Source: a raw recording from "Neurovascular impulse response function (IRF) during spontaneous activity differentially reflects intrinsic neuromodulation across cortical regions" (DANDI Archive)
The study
The authors use widefield imaging of the dorsal cortex in awake, head-fixed mice to compare spontaneous population calcium activity, haemoglobin changes and release of noradrenaline or acetylcholine, while tracking arousal.

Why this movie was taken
It is one of many resting-state recordings, not chosen for what it shows; no stimulus or drug is given. The mouse is a male Thy1-jRGECO1a with cranial windows over both hemispheres, anterior up (the picture may be rotated or mirrored). Left panel: neuronal calcium (jRGECO1a). Middle: acetylcholine (GRAB-ACh). Right: total haemoglobin, i.e. blood volume from reflectance. All show the same field as change from each pixel's clip median; brighter is more. Black is outside the exposed cortex. The clip is 54 s (181 frames, about 0.3 s apart) of a 10 Hz recording; in the middle and right panels every second frame is interpolated. Maps are smoothed, single cells are not resolved, and vessel artefacts can remain in the corrected fluorescence. Grey ranges: calcium -4.8 to +12.3% and GRAB -3.4 to +7.6% dF/F, haemoglobin -3.9 to +4.1 uM. No spatial scale. Pupil, whisking and body movement were recorded alongside.

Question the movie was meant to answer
How do spontaneous calcium activity, acetylcholine and blood volume relate in space and time across the cortex, and does their relation depend on arousal?

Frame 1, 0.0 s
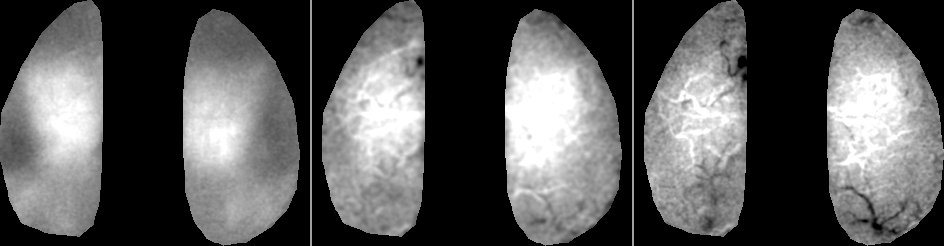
Excitatory pyramidal neurons in the dorsal cortex of an awake mouse express jRGECO1a, so the calcium map pools their spiking and dendritic input. Basal forebrain axons release acetylcholine across the same tissue, which GRAB-ACh reports at the cell surface. Pial and penetrating arterioles normally dilate about a second after local activity, raising total haemoglobin, and neuromodulators released with arousal can also set vessel tone. With no stimulus, the recording asks how tightly these three follow one another, and whether arousal changes that.

The cortex is already in an active episode. Neurons in the medial-central cortex of both hemispheres, probably motor and limb or trunk somatosensory areas, have raised calcium, about 10% above median, while frontal and especially lateral cortex, perhaps including whisker areas, are lower. This mirrored pattern suggests callosal or shared subcortical drive. No large movement is recorded with it: whisking and body movement average close to their recording medians over the opening 2 s, and the pupil (61%) is only slightly above its own (57%). Acetylcholine and blood volume are high over much the same territory. Because haemoglobin usually lags, the activity probably began before the clip. Branching surface vessels there hold extra blood, whereas some posterior vessels are below their median, so the vascular response is regional. The vessel pattern also appears in the GRAB-ACh map, so part of that signal may be uncorrected blood absorption. One frame cannot establish order.

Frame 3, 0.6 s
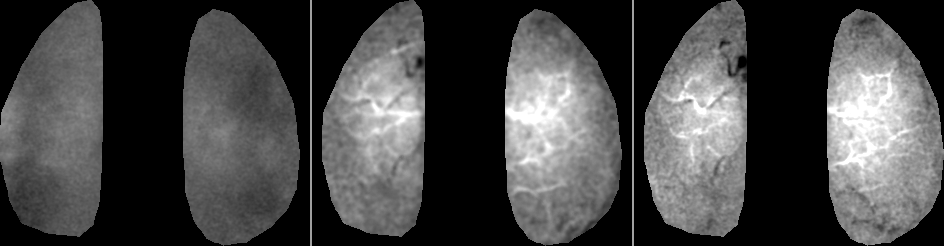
The burst of pyramidal activity collapses within about half a second, while blood volume stays raised. Calcium in medial-central cortex falls together in both hemispheres, losing about two fifths by 0.3 s and about three quarters by 0.6 s, which leaves a residue of 2–3% above the median. jRGECO1a itself takes a few hundred milliseconds to decay, so spiking probably dropped sharply around the start of the clip, perhaps because a shared drive was withdrawn. The lateral edge of one hemisphere rises modestly as posterolateral cortex dims, so activity is also redistributed.

Acetylcholine falls too, but less completely, which fits reduced release, enzymatic breakdown and slow sensor unbinding. As its diffuse part fades, the vessel tree stands out, matching the haemoglobin map and strengthening the case that this residue is haemodynamic contamination.

Haemoglobin remains high over the previously active territory, as expected if arteriolar dilation outlasts the activity that recruited it. The under-filled posterior vessels return toward their median, so blood volume is changing differently there.

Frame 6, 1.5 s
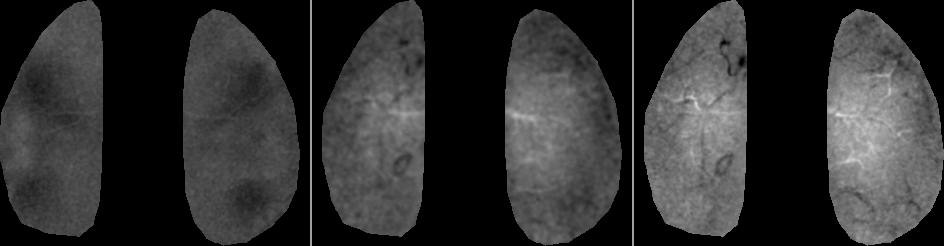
Cortical activity has broken into brief local events while the blood response to the earlier burst subsides. Pyramidal neurons at the lateral edge of one hemisphere quieten by 0.9 s, fire again at 1.2 s with a weaker counterpart opposite, then fade by 1.5 s. This is probably somatosensory cortex, perhaps whisker-related, though whisking is not shown. Mirrored anterolateral and posterolateral patches then fall below their medians, the latter perhaps visual cortex. Synchronised withdrawal of excitatory input or local inhibition could explain this; calcium cannot separate them.

Blood volume drains from the medial vessel tree and surrounding tissue as arterioles probably regain tone, but remains above its median there about a second after calcium fell. The lateral event has no clear blood response yet, and may be too recent or small for one.

Acetylcholine falls broadly, without a matching lateral rise, so its diffuse part behaves more globally than calcium. Fading vessels in its map still mirror haemoglobin, so some of that fall may be haemodynamic.

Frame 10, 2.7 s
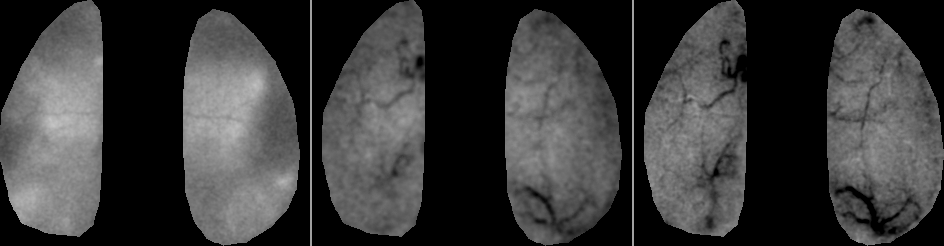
Pyramidal neurons enter a second bilateral activation while blood volume is still falling from the first. A lateral focus recovers briefly at 1.8 s, slightly behind its earlier place and with only a weak counterpart opposite. Activity then appears in the previously quiet posterolateral cortex by 2.1 s, through spread or sequential recruitment; sampling cannot distinguish these. By 2.4 s medial-central calcium rises almost together on both sides, and it strengthens to about 6% by 2.7 s while lateral cortex stays low. This repeats the opening pattern, favouring a recurrent shared network drive over a single local wave. Whisking between 2 and 4 s averages about twice its recording median while body movement stays at baseline, so the activation probably belongs to a whisking bout.

Blood volume drops to or below its median, most deeply in posterior and midline vessels. The opposite movement of calcium and haemoglobin is expected if the vascular response is too slow for the new activity; arteriolar tone is probably still recovering.

Acetylcholine only begins to turn upward at the end of this interval, after calcium has risen, so it shows no sign of preceding the activation; sensor delay could hide a short lead. Its vessels darken with haemoglobin, again suggesting contamination.

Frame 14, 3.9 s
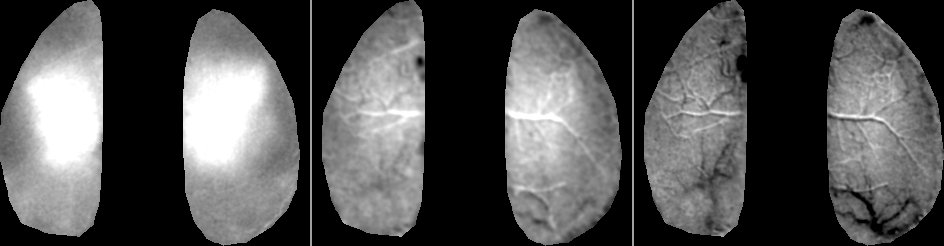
Pyramidal neurons across medial-central cortex now fire in a far stronger, mirrored burst. Their calcium holds near 6% at 3.0 s, climbs through 3.3–3.6 s, and exceeds the display range on both sides by 3.9 s. The activity at 2.4–2.7 s was therefore a weak prelude rather than the full second burst. Recurrent excitation, callosal coupling or a shared thalamic drive could recruit both sides this fast. Frontal cortex remains comparatively low, so recruitment is regional.

Acetylcholine is already rising diffusely by 3.0 s, within about half a second of the prelude, and keeps climbing to the calcium peak, so it leads the peak but not the onset of activity. Basal forebrain release with whisking is plausible, since whisking is high in these seconds while body movement is not; in other work cholinergic axons across dorsal cortex follow whisker movement [PMC10238096]. Vessel contamination persists.

Blood volume rises along transverse vessels between 3.0 and 3.6 s, too early to be a response to the 3.9 s peak. Arterioles may be answering the prelude or an arousal signal, but brain displacement could also produce such sharp, sudden vessel contrast, and the paired bright and dark edges on these vessels favour it. Posterior vessels remain under-filled.

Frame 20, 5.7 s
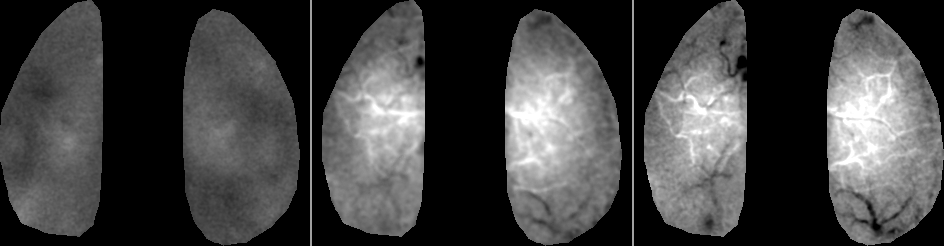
Pyramidal neurons shut down the large burst in stages, while the arterioles mount what is probably its delayed blood response. Medial-central calcium falls from 4.2 s, first in one hemisphere; the other keeps a strong medial focus until 4.8 s, so local recurrent activity or unequal input probably outlasts the shared drive. A moderate plateau, with a small lateral focus on the earlier-fading side, lasts through 5.4 s. Both hemispheres then drop together to near median by 5.7 s, suggesting a common loss of excitation.

Blood volume rises from 4.8 s through a branching arteriolar network and surrounding tissue, about a second after the calcium peak and over the same territory, as neurovascular coupling predicts. Because the earlier transverse-vessel signal fades by 4.5 s and vessel outlines also appear in calcium, I now think brain movement contributed substantially to it. Posterior vessels stay under-filled.

GRAB-ACh stays high as calcium collapses, but its pattern increasingly copies haemoglobin, so sustained acetylcholine release cannot be separated from contamination.

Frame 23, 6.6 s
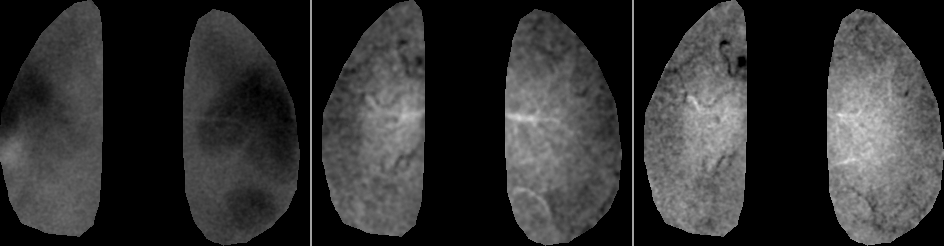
Pyramidal neurons in much of one hemisphere go quiet after the burst, while the blood response it recruited drains away. Calcium in that hemisphere falls below its median anterolaterally by 6.0 s, and the quiet zone deepens and reaches medially by 6.6 s, with a separate posterolateral patch. The opposite side shows only a smaller anterolateral dip, so the hemispheres are less matched than during the burst. Withdrawn excitation, local inhibition or post-burst hyperpolarisation could all explain this. Absorption by blood is a poor explanation, because the patches deepen as haemoglobin falls.

Lateral neurons on the less-quiet side fire briefly at 6.0 s, fade, then reactivate weakly and slightly more posteriorly at 6.6 s, without a clear counterpart opposite. Local or one-sided sensory input is plausible.

Blood volume falls from the medial vessels, leaving a diffuse medial excess, while under-filled posterior vessels recover. GRAB-ACh falls broadly too, fitting declining release, but a posterior vessel brightens there without matching haemoglobin gain, so its contamination is not a simple copy.

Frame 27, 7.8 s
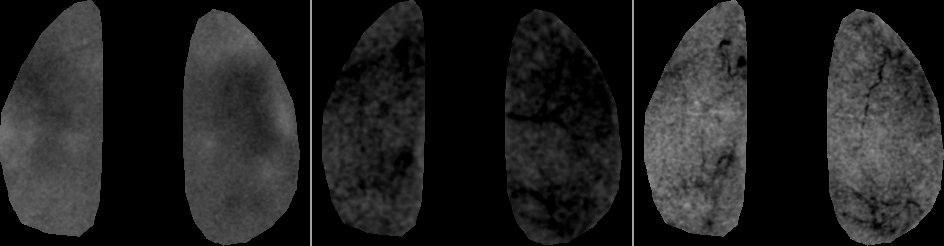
Acetylcholine signal collapses across the whole exposed cortex, while pyramidal neurons settle into low, patchy activity. GRAB-ACh falls fastest between 6.6 and 7.2 s, then more slowly, ending about 2.2% below its median, its lowest level so far. Tissue haemoglobin falls with it, to about 1.3 µM below its own median, so blood absorption or oxygenation could account for part of the drop. Reduced basal forebrain firing with breakdown of transmitter remains plausible, as whisking is low in these seconds. A simple decline in arousal is not recorded, because the pupil stays wide (64%) and body movement rises to well above its median.

The transverse vessel reverses from bright to dark in GRAB-ACh without matching haemoglobin loss, so vessel residue persists.

Calcium largely recovers in the quieter hemisphere by 6.9 s, except anterolaterally, where the deficit broadens again by 7.8 s. Lateral neurons on the opposite side strengthen at 6.9 s; their counterparts follow at 7.5 s, suggesting staggered callosal recruitment or separate sensory inputs.

Vessels over the quiet anterolateral cortex lose blood by 7.5 s, consistent with a delayed response to less activity, though neuromodulatory constriction is possible. Posterior vessels empty again, so their recovery was brief.

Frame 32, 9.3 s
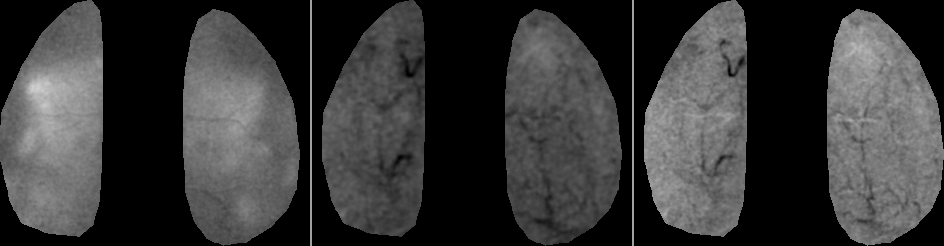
Pyramidal neurons move through separate lateral, frontal and medial-central phases, ending in another bilateral burst. Lateral cortex, probably somatosensory, fires on both sides at 8.1 s. As it fades, frontal neurons, already active, strengthen through 8.4 s, suggesting sequential sensory-to-motor recruitment, though overlapping independent inputs are possible. By 8.7 s most cortex is quiet. Weak activity then returns, with an anterolateral focus in one hemisphere at 9.0 s, and broad medial-central firing follows on both sides at 9.3 s, strongest near that focus. Frontal cortex is relatively low again, so it is not simply part of the medial burst.

Acetylcholine recovers steadily toward its median from 8.1 s, before the burst. Renewed basal forebrain release is plausible, but tissue haemoglobin rises over the same second or so, so shared contamination could contribute.

Blood volume rises over frontal cortex of one hemisphere by 8.7–9.3 s, a plausible delayed response to its firing. Between about 9.0 and 9.6 s tissue and transverse vessels gain blood together. That is early for a response to the burst; body movement is high throughout 8–10 s, so movement-related flow or brain displacement may contribute.

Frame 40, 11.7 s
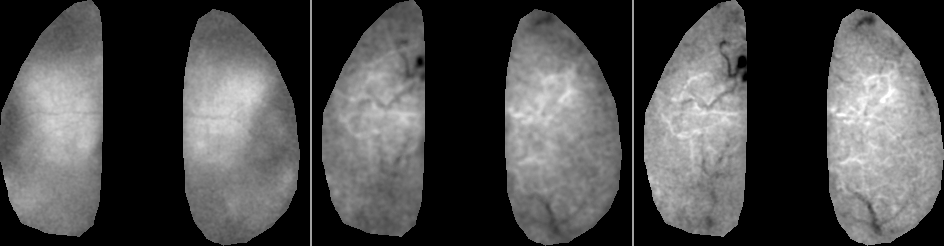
Pyramidal neurons abandon the 9.3 s burst within a second, then re-enter a stronger, sustained one. Calcium fragments by 9.6 s and is largely quiet by 10.2–10.5 s, except for a fading anterolateral focus in one hemisphere. Medial-central cortex then fires on both sides by 10.8 s and stays near 7–8% through 11.7 s, while frontal and lateral cortex lag. Whisking is again about twice its recording median in these seconds, and body movement has returned to baseline, so a shared whisking-linked drive is plausible.

Large vessels and the tissue around them lose haemoglobin abruptly between 10.2 and 10.8 s, together with the burst's onset at this sampling, and have largely recovered by 11.4 s. Such a fast loss is unlikely to be neurovascular coupling. The vessel tree darkens as a whole without paired edges, so real emptying, by venous pressure or constriction, fits better than brain displacement. By 11.7 s finer branching vessels, probably arterioles, and tissue over the active cortex fill, at a delay suiting a response to the burst.

Diffuse GRAB-ACh stays level just above its median from 9.6 to 10.8 s, even as haemoglobin drops, then climbs after the burst has begun. Release following the activity or the whisking is plausible. Its later rise increasingly copies the vessels, so contamination is likely.

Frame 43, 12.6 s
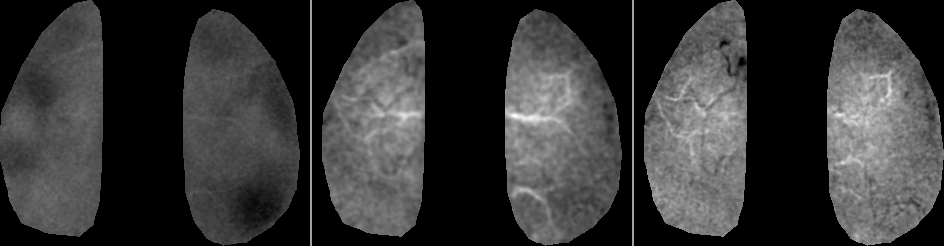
Pyramidal neurons end the sustained burst abruptly as its vascular response peaks. Medial-central calcium drops sharply on both sides between 11.7 and 12.0 s, anterior part first; a weaker posteromedial remnant and a brief lateral focus in one hemisphere are gone by 12.3 s. By 12.6 s posterolateral cortex in that hemisphere, perhaps visual, falls well below its median, while the other dips anterolaterally. Such unequal troughs suggest local inhibition or lost input beyond the shared shutdown.

Blood volume peaks at 12.0 s in branching vessels, probably arterioles, over the earlier anterolateral calcium maximum, a little over a second after the burst began, supporting neurovascular coupling. It then falls quickly, while the under-filled posterior vessel recovers.

Diffuse GRAB-ACh outlasts the calcium, fitting slower transmitter and sensor decay, and is only fading by 12.6 s. Transverse, frontal and posterior vessels brighten there without matching haemoglobin gain. These are probably veins receiving more oxygenated blood, which would alter absorption without changing total haemoglobin, though displacement remains possible.

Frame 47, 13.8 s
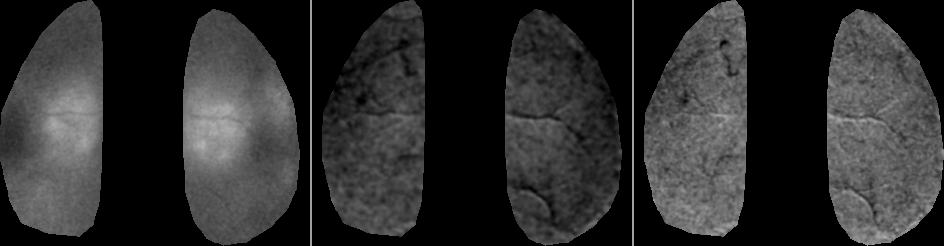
Pyramidal neurons pass through a shifting quiet phase, then fire together in a new bilateral burst as GRAB-ACh nears its lowest level of this interval. The posterolateral trough in one hemisphere eases at 12.9 s and returns by 13.2 s. Meanwhile calcium sinks in anterolateral bands on both sides, and by 13.5 s the deepest loss lies at the lateral edges. Medial-central cortex then brightens on both sides within 0.3 s, while parts of lateral cortex stay low. A network released from widespread silence could do this, as could abrupt shared input.

Acetylcholine falls steadily to about 1% below its median with no visible rise before the burst, so a burst can start without a cholinergic prelude. In other work low cholinergic activity accompanies synchronised cortical states and basal forebrain stimulation desynchronises the cortex [PMC3540901], which would fit such sudden shared firing; sensor lag could still hide very recent release.

Arterioles probably regain tone as their branches fade by 13.5 s. At 13.8 s, paired bright and dark edges on the transverse vessel suggest brain displacement, rather than a blood response to the burst.

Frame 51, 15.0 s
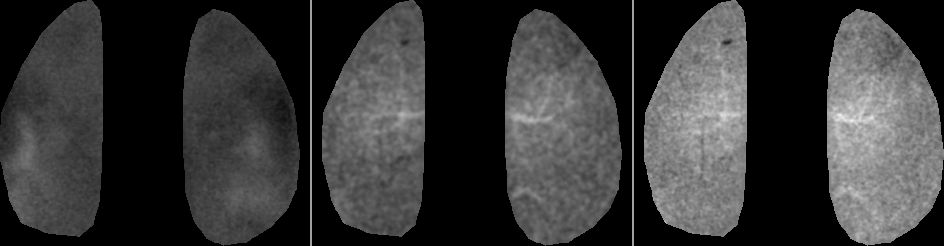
Pyramidal neurons complete a brief bilateral burst, then lateral cortex that had stayed quiet takes over as the blood response builds. Medial-central calcium peaks at 14.1 s, spreading anterolaterally in both hemispheres, falls by about 60% by 14.4 s and is near its median by 14.7 s, so the shared drive was short. Lateral neurons in one hemisphere brighten by 14.7 s. By 15.0 s this activity lies slightly more posteromedially, with a weaker opposite counterpart where calcium was low during the burst, beside a deepening anterolateral trough. Release from burst-related inhibition or staggered sensory input could explain the handover.

Tissue haemoglobin over the formerly active cortex rises from 13.8 s to about 1.1–1.4 µM by 14.4 s and holds there through 15.0 s as fine branches, probably arterioles, fill. The rise therefore trails calcium by only about half a second, faster than after the larger bursts.

Diffuse GRAB-ACh climbs mostly after the calcium peak, reversing its earlier fall. Delayed acetylcholine release is possible, but the signal increasingly copies the haemoglobin branches and transverse vessel, so contamination may account for much of it.

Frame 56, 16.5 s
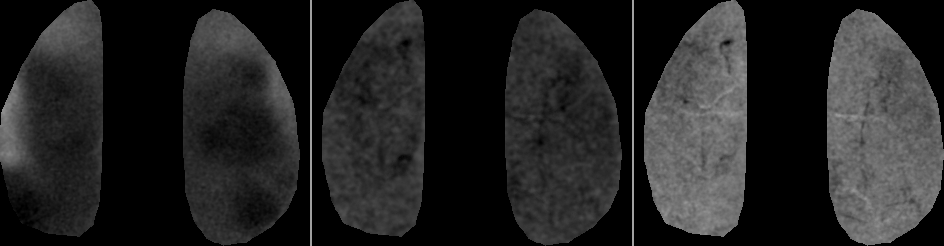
Pyramidal neurons move into the reverse of the burst pattern, with lateral and frontal cortex active and medial-central cortex suppressed. Mirrored anterolateral troughs deepen at 15.3–15.6 s while the lateral foci weaken and shift posteriorly and frontal calcium begins to rise. Lateral edges brighten by 15.9 s, one focus strengthening through 16.5 s while its counterpart lapses at 16.2 s and returns more anteriorly, so the coupling is loose. By 16.5 s medial-central and posterolateral calcium lies below its median on both sides. Competing networks or shifting thalamic input could produce this alternation.

Acetylcholine signal falls across the whole exposed cortex, to about 1.4% below its median by 16.2 s. Tissue haemoglobin falls more modestly, to about 0.7 µM below its own, so reduced basal forebrain release is plausible but not cleanly separable from blood. Lateral firing evidently does not need high acetylcholine.

Blood volume drains from the former burst territory. Anterolateral vessels in one hemisphere become under-filled by 16.2 s, about a second after its calcium trough deepened, consistent with vessels following reduced activity.

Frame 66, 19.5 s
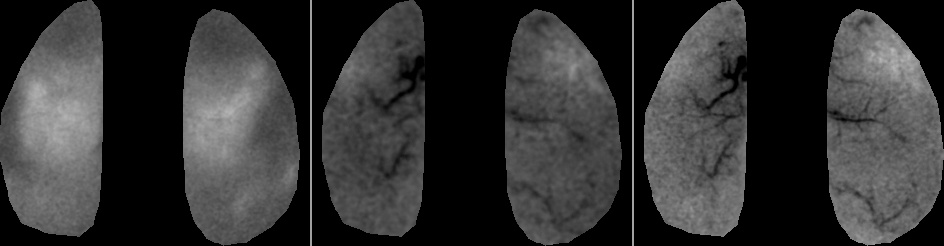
Pyramidal neurons hand activity from lateral to anterolateral cortex, then to another broad bilateral burst. Lateral activity lapses by 17.1 s and partly returns at 17.4 s, while anterolateral cortex is suppressed. By 17.7 s that cortex has reversed within a single 0.3 s step, with mirrored foci that peak around 18.6 s, perhaps in orofacial motor or sensory areas. They fade by 18.9 s and partly return at 19.2 s, as medial-central cortex begins to fire; by 19.5 s it is broadly active on both sides, again with frontal and lateral cortex lower.

Blood volume rises diffusely over both anterolateral foci between 18.0 and 18.6 s, and lasts longer in one hemisphere, a delay consistent with neurovascular coupling. Large branching vessels lose haemoglobin abruptly between 18.6 and 19.2 s, as medial-central firing begins, much as at 10.8 s. Their tree lacks paired edges, favouring real emptying or constriction over simple displacement. Body movement is at baseline from 18 to 20 s while whisking is raised, so facial rather than body movement, or arousal, is the likelier companion.

Diffuse GRAB-ACh recovers slowly from about 17.4 to 18.6 s, pauses just below its median, and climbs clearly only with the burst. Its vessels and anterolateral patch copy haemoglobin, so local contamination is likely.

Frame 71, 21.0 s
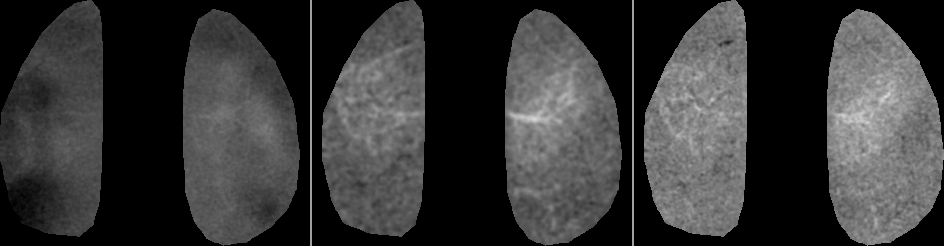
Pyramidal neurons narrow the broad burst into mirrored anterolateral foci, then shut down within about 0.3 s. Calcium in the foci peaks at 20.1 s, while lateral cortex behind them stays low. By 20.4 s, the focus in one hemisphere has become a trough, whereas its counterpart keeps weak activity. This asymmetry favours local inhibition or post-burst hyperpolarisation on top of a shared loss of drive. Lateral neurons stay modestly active through 20.7 s, then fade, more completely on the trough side, and posterolateral troughs deepen on both sides by 21.0 s.

The emptied large vessels largely refill by 20.4 s, although a posterior vessel first empties further at 19.8 s. Finer branches, probably arterioles, fill over the burst territory at 20.4–20.7 s, about a second after the burst became broad, then begin to fade.

Diffuse GRAB-ACh rises through 20.4 s and outlasts calcium, consistent with continued acetylcholine release or slow sensor decay. The transverse vessel stays bright there as haemoglobin fades, so oxygenation-related contamination is likely.

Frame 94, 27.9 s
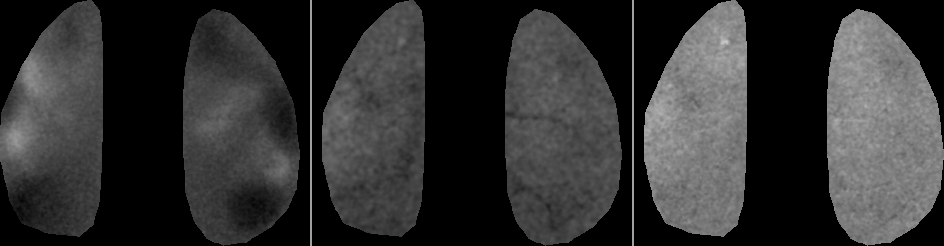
Pyramidal neurons fire two bilateral bursts, then hand activity to lateral, frontal and again lateral cortex. Calcium is low, with lateral troughs, at 22.2 s. Medial-central cortex becomes active at 22.5 s, peaks at 23.1 s and is back near its median by 24.0 s; a second, sharper burst follows at 24.6 s, strongest in one hemisphere. By 25.2–25.5 s lateral foci have replaced it. By 26.7 s frontal neurons are active above mirrored anterolateral troughs. A weak medial-central activation passes at 27.3 s, and by 27.9 s the frontal–lateral pattern has reversed in one hemisphere. Whisking is raised at 22–26 s, but the pupil has narrowed to 51%, its smallest so far, so bursts still occur as arousal declines.

Diffuse GRAB-ACh lies about 1.4% below its median at 22.2 s while tissue haemoglobin is only modestly low, so reduced acetylcholine release is plausible. It rises alongside the first burst, but gains only about 0.3% at the second, so a strong burst need not bring a large cholinergic rise.

Posterior vessels, probably veins, empty deeply between 24.0 and 24.6 s, with the second burst, and largely refill by 25.2 s. Body movement is flat, so pressure or tone changes linked to arousal or whisking are guesses. Lateral tissue beside the reactivated foci gains blood by 27.9 s in one hemisphere, perhaps a delayed response to the earlier lateral firing.

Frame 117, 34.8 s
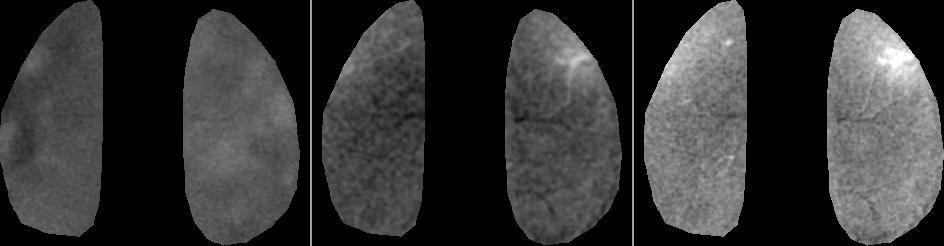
Pyramidal neurons switch from broad bursts to local lateral activity, and one anterolateral focus is followed by an unusually clear local blood response. Medial-central calcium rises only weakly and briefly, to about 2.5% at 30.0 s. Posterolateral foci appear by 31.2 s, then mirrored anterolateral edges brighten at 32.4 s and strengthen to a peak at 34.2 s, more in one hemisphere, beside separate lateral foci. They collapse at 34.5 s, as medial-central cortex shows another weak bilateral rise. Tissue haemoglobin over the stronger focus climbs from 33.3 s to nearly 4 µM by 34.8 s, with fine branches running medially, and gains about half as much opposite. The delay and place fit neurovascular coupling, and dilation probably spreads upstream along feeding arterioles. Similar foci at 18–20 s drew a much smaller gain, so the response does not scale simply with calcium.

Before this, a long vessel running back from beside that focus lost blood from 28.8 to 30.0 s, while local calcium was low, and recovered by 30.6 s.

Acetylcholine stays low over most cortex, so these local events need no widespread release. The bright GRAB-ACh patch at 34.8 s copies haemoglobin down to its branches, so contamination is likely, although local release cannot be excluded.

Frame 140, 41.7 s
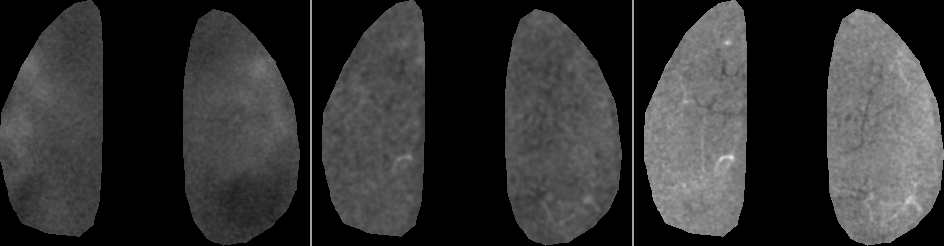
Pyramidal neurons in lateral and anterolateral cortex swing between activity and deep silence, with only weak medial-central activity near 35 and 41 s. Lateral foci fire in both hemispheres around 35.4–36.0 s, beside anterolateral troughs. By 37.2 s both lateral territories fall silent, one to the display floor. Anterolateral and lateral-edge neurons are active again by 39.3 s, suppressed by 40.5 s and modestly active by 41.7 s. Such mirrored alternation suggests shared thalamocortical or callosal drive followed by inhibition or reduced excitation.

The intense anterolateral blood response persists to 35.7 s and is largely drained by 36.6 s. Around 35.7–36.0 s, transverse and posterior vessels brighten in GRAB-ACh without matching haemoglobin gain, probably from oxygenated venous outflow or movement. Posterolateral branches in one hemisphere fill by 40.5 s, after brief local firing at 38.4–39.0 s, but stay full despite low calcium, so coupling to local activity is uncertain.

Diffuse GRAB-ACh rises to about 1.5% at 35.4 s, just after the weak broad calcium rise at 34.5–35.1 s and within a raised-whisking period. Tissue haemoglobin rises with it, so release and contamination are inseparable. It dips to about −1% at 37.2–38.4 s, as whisking falls and cortex is quiet, then returns near its median alongside rising haemoglobin.

